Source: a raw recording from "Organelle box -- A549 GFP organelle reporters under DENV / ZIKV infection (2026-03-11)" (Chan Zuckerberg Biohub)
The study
Live human lung adenocarcinoma A549 cells, each well carrying one of six GFP-tagged organelle markers, were imaged in 3D every 6 h in two uninfected wells, one Dengue-infected and one Zika-infected condition.

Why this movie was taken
It is one of 9 fields from Zika well D3, part of a collection for comparing organelles across conditions; it was not chosen for its content. Left, grey: GFP-tagged PNPLA2, given as a lipid droplet marker. Right: label-free phase of the same field, one plane, reconstructed from brightfield. Four frames, at 0, 6, 12 and 18 h after the first; filming began an unspecified few hours after virus was added, and the dose is not given. Scale 0.353 µm per pixel, so each panel is about 210 µm wide. GFP is a maximum projection that may not span the full cell depth, reduced in size, with gamma 0.7 and fixed contrast; the brightest parts can saturate. Bleaching, drift and focus are uncorrected. No channel shows which cells are infected, and cells can move, divide or detach unseen between frames. Fields of one well may overlap and are not independent replicates.

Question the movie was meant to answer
In a Zika-exposed well, do the PNPLA2 signal and the cells' number, shape or phase texture change over 18 h, and if so how, compared with uninfected and Dengue fields?

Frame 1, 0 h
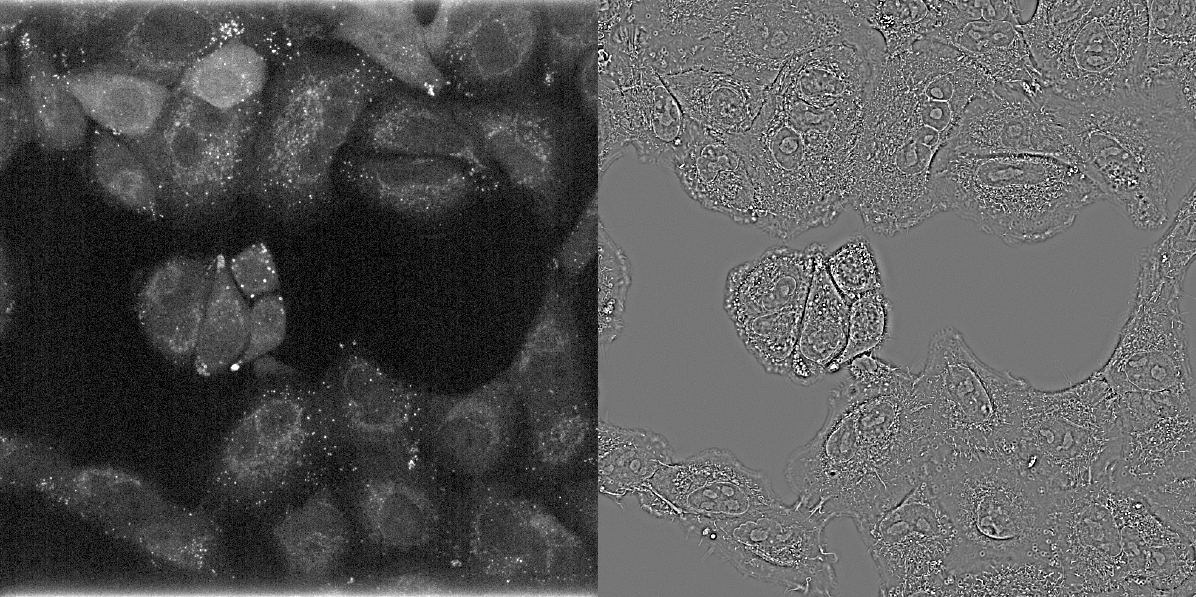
These A549 lung epithelial cells are still a spread, adherent sheet, with PNPLA2 distributed between a diffuse pool and many small puncta. PNPLA2 (ATGL) is the lipase that starts triglyceride breakdown: it docks on lipid droplets and, boosted by ABHD5 and restrained by G0S2, cleaves off the first fatty acid for membrane synthesis or mitochondrial oxidation. In other work, Zika replicates on remodelled ER, where droplets also form, and flavivirus capsid can bind droplets, so infection could plausibly shift this lipase or its stores.

Here most cells carry puncta around the nucleus and out toward their margins, over a reticular haze that probably includes ER and cytosolic enzyme. The puncta are likely lipase-coated droplets, though no lipid dye confirms it. Signal varies between neighbours: a few cells are bright and mostly diffuse, probably reflecting uneven expression or greater thickness.

In phase, the cells bordering the open space keep broad, thin lamellae, and nuclei with distinct nucleoli remain clear. One compact island is less spread, with large bright PNPLA2 spots at its cell edges and tips; it could be recently divided, poorly attached or stressed. I see no widespread rounding or vacuolation, but this is already hours after virus addition, so it is not an uninfected baseline.

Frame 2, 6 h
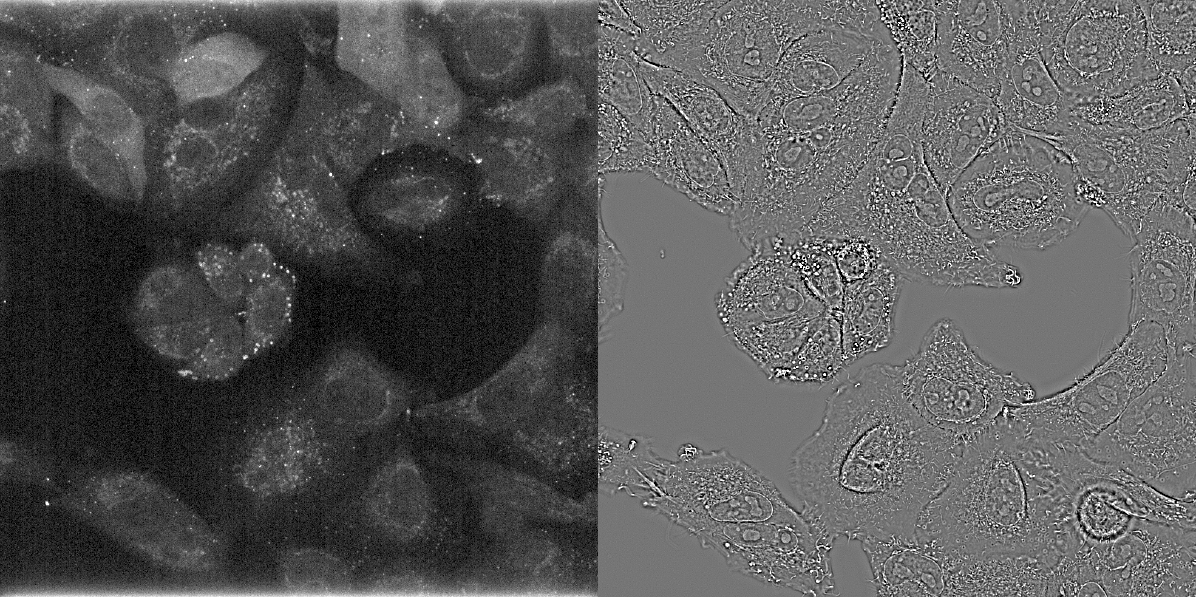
The sheet stays alive and motile, closing in on the open space while it loses many of its PNPLA2 puncta. Cells of the upper sheet push broad lamellae out to meet the island, and one stretches a long protrusion into the gap; cells now cover about 81% of the field, up from 76%. Such spreading depends on actin-driven protrusion and adhesion, so these cells show no general collapse.

In the spread cells, bright puncta fall by about half, most obviously near the margins, and the remainder sit mostly near the nucleus. Droplets could have been consumed by lipolysis, have shed lipase, or have been carried inward along microtubules. Bleaching alone is unlikely because the diffuse PNPLA2 signal does not dim, but the remaining puncta are slightly broader, so softer focus could hide some of the faintest.

The island's cells rearrange into a tight rosette and keep about as many bright spots as before, now beading its outer rim rather than gathering mainly at a few tips. Its persistence argues against imminent detachment. One rounded cell in the lower sheet has no matching bright PNPLA2 signal; it may be in mitosis or dying. None of this identifies infection.

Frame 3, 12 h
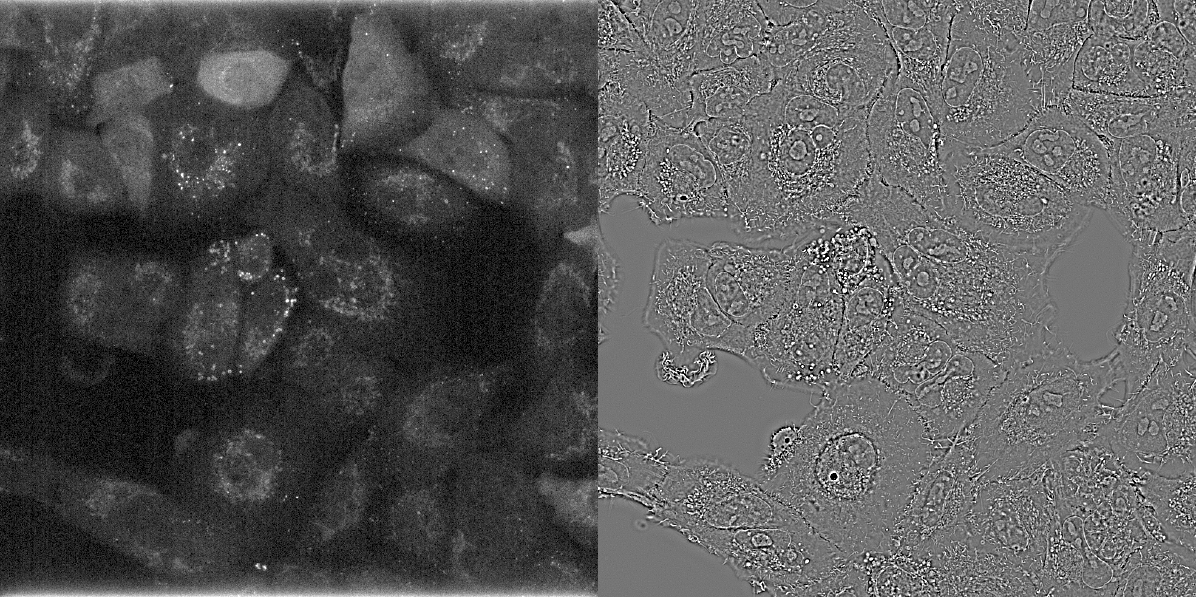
The sheet has largely closed around the island, which is opening out; cells now cover about 90% of the field. Cells on its free side flatten into a broad lamella, while its other cells abut neighbours from both sheets, leaving only a small gap beyond. This spreading weakens the idea that the whole island was failing to attach. Its still-compact cells keep bright PNPLA2 spots along their margins; some match refractile granules in phase, supporting lipid droplets.

PNPLA2 gathers closer to several nuclei, but neighbouring cells differ. One multinucleate upper cell regains brighter puncta, arcing around its largest nucleus among dense phase granules, as droplet growth or lipase recruitment would produce; brightening argues against bleaching there. In a large lower cell, the signal that lay mostly to one side is again a perinuclear ring, as at the start, but its bright puncta fall to less than half while its overall PNPLA2 signal barely changes. That fits redistribution with less lipase on droplets better than droplet growth, unless focus softened. Zika can reorganise perinuclear ER, but this pattern does not identify infection.

Granular, folded bodies with little PNPLA2 cling to two free edges; they could be ruffling lobes, shed fragments or dying cells. The earlier rounded cell is no longer recognisable; it may have divided, respread or detached.

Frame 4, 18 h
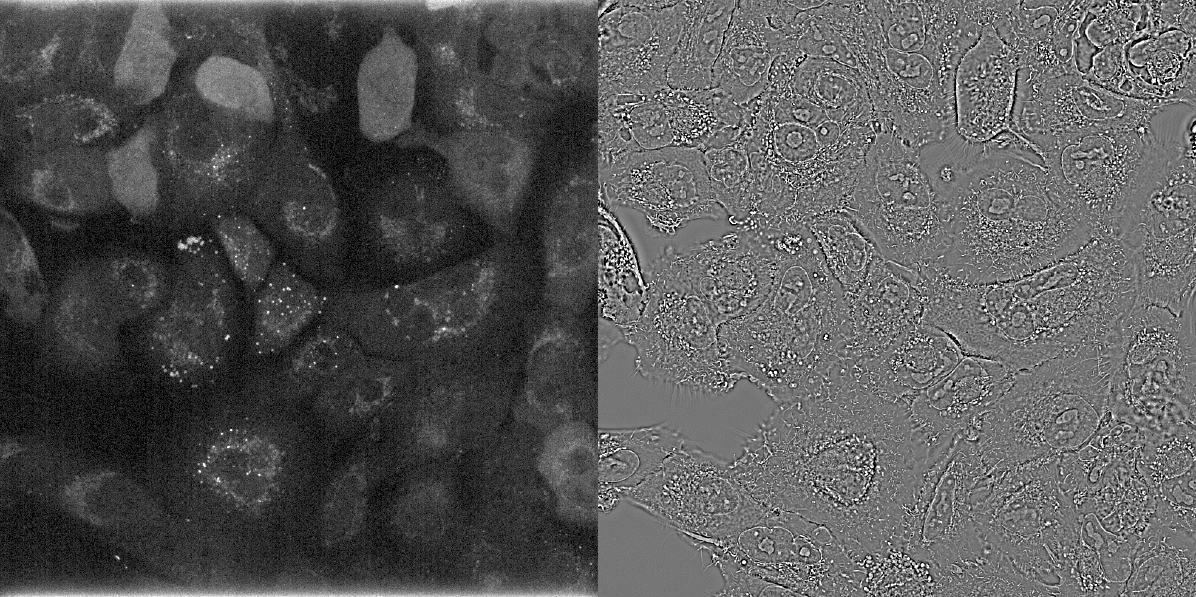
The sheet has absorbed most of the island, covering about 95% of the field, and PNPLA2 distribution changes differently from cell to cell. In the island's two small compact cells, spots that lined the rims now scatter across the cell body; the smaller one has elongated and lost its sharp phase contrast, so flattening may have dispersed its droplets. The larger neighbour instead keeps dense spot clusters at its two ends, so dispersal is not general. The gap beyond has filled with broad, thin cells, while a free edge on the other side persists.

The large lower cell keeps its perinuclear ring and its bright puncta roughly double, returning to about their 6 h number, with phase granules along the ring. Its total signal hardly rises, which favours lipase returning to droplets over net accumulation. The multinucleate upper cell loses part of its arc. A diffuse, punctate upper cell, probably the same one, has dimmed by about a fifth and lost its spots, yet keeps a cluster of phase granules beside its nucleus; the lipase may have left bodies that remain, though focus could contribute.

A bright upper neighbour has drawn into a compact body about 600 µm² in area, leaving fine fibres across the space beside it: it is retracting, perhaps toward division or detachment, with no mitotic chromosomes visible. A thick, granular cell also appears at one edge of the field. Large rounded compartments in cells at one corner, flat before, could be vacuoles or blebs. Zika can cause ER-derived vacuolation in other work (PMC6971992), but these isolated changes amid a largely intact sheet cannot be assigned to infection without a marker.

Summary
PNPLA2 (ATGL) starts triglyceride breakdown at the droplet surface, so its puncta probably mark lipase-coated droplets and its haze an ER and cytosolic pool. At 0 h many A549 cells carried puncta from nucleus to margin, and a compact island held bright spots at its cell edges and tips. By 6 h bright puncta in the spread cells had fallen by about half, while the island kept its spots and formed a beaded rosette as the upper sheet pushed lamellae toward it.

By 12 h the sheet had reached the island, whose free side flattened, and PNPLA2 sat closer to several nuclei. A large lower cell had few bright puncta in its perinuclear ring at 12 h and regained them by 18 h. By then rim spots had scattered in the island's two small cells but stayed clustered at the ends of a larger one, and most of the gap had filled. Lipolysis, lipase leaving or rejoining droplets, and inward transport could all contribute. Adhesion and motility clearly persisted, while few cells rounded, retracted or carried blebby bodies.

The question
Partly. Bright PNPLA2 puncta fall from about 620 to 340 in the first 6 h and 270 at 18 h, although cell coverage rises from 76% to about 95%. Another field of this Zika well falls too (about 370 to 270), as does one Dengue field (440 to 180), whereas three fields from two uninfected wells hold steady or rise (590 to 700, 310 to 405, 545 to 535). Per covered area, the fall is 57 to 73% in the infected wells and 15 to 31% in the uninfected ones. Diffuse signal declines little in both, so bleaching is a poor explanation, but puncta in both Zika fields become broader after 0 h and those in uninfected fields do not. Softer focus could therefore explain much of the Zika difference, and well-to-well variation is not excluded with one well per virus.

Spreading is not visibly impaired: coverage rises in every field compared, though I cannot give a reliable cell count. Fine phase granules per covered area rise slightly in the infected fields (9 to 22%) and fall in the uninfected ones (19 to 31%), a weak sign that also depends on focus. Widespread death or vacuolation is absent here; isolated rounding and folded edge bodies also occur in uninfected fields. The puncta loss is a candidate infection effect, shared by both viruses, but no marker shows which cells are infected. In other work Zika reduced droplets through lipophagy in hepatoma cells (PMC9667116) but increased them in neural cells (PMC9992922), so either direction is plausible.

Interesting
1. Bright upper cells hold smooth PNPLA2 signal with few puncta and little nuclear shadow, clearest at 12 and 18 h. Similar cells occur in uninfected and Dengue fields, so this is not specific to Zika. High lipase levels may consume the droplets it would bind: in hepatoma cells, lipase and its activator ABHD5 expressed together left few droplets and a mostly dispersed lipase (PMC7316345). GFP could also have been cleaved off, or the cells could be thicker. The pattern is fairly sure, the cause is not. Test with a lipid dye, a GFP blot and a lipase-dead PNPLA2.

2. Lipase and droplets may uncouple. The large lower cell loses and regains bright puncta (6 to 18 h) with little change in total signal, and an upper cell loses its PNPLA2 spots by 18 h while phase granules remain. I am moderately sure of the changes, unsure whether the granules are droplets and of any viral link. Test with a lipid dye, 3D stacks and NS3 or dsRNA staining, with and without ATGL inhibition.

3. Two small island cells lose their rim spots as they join the sheet (12 to 18 h), while a larger neighbour keeps clusters at its ends. Crowding or spreading may position droplets, but not uniformly. Confidence is low to moderate; thickness, projection and cell identity across 6 h contribute. Test with micropatterned cells and microtubule disruption in uninfected cultures, imaging every few minutes.

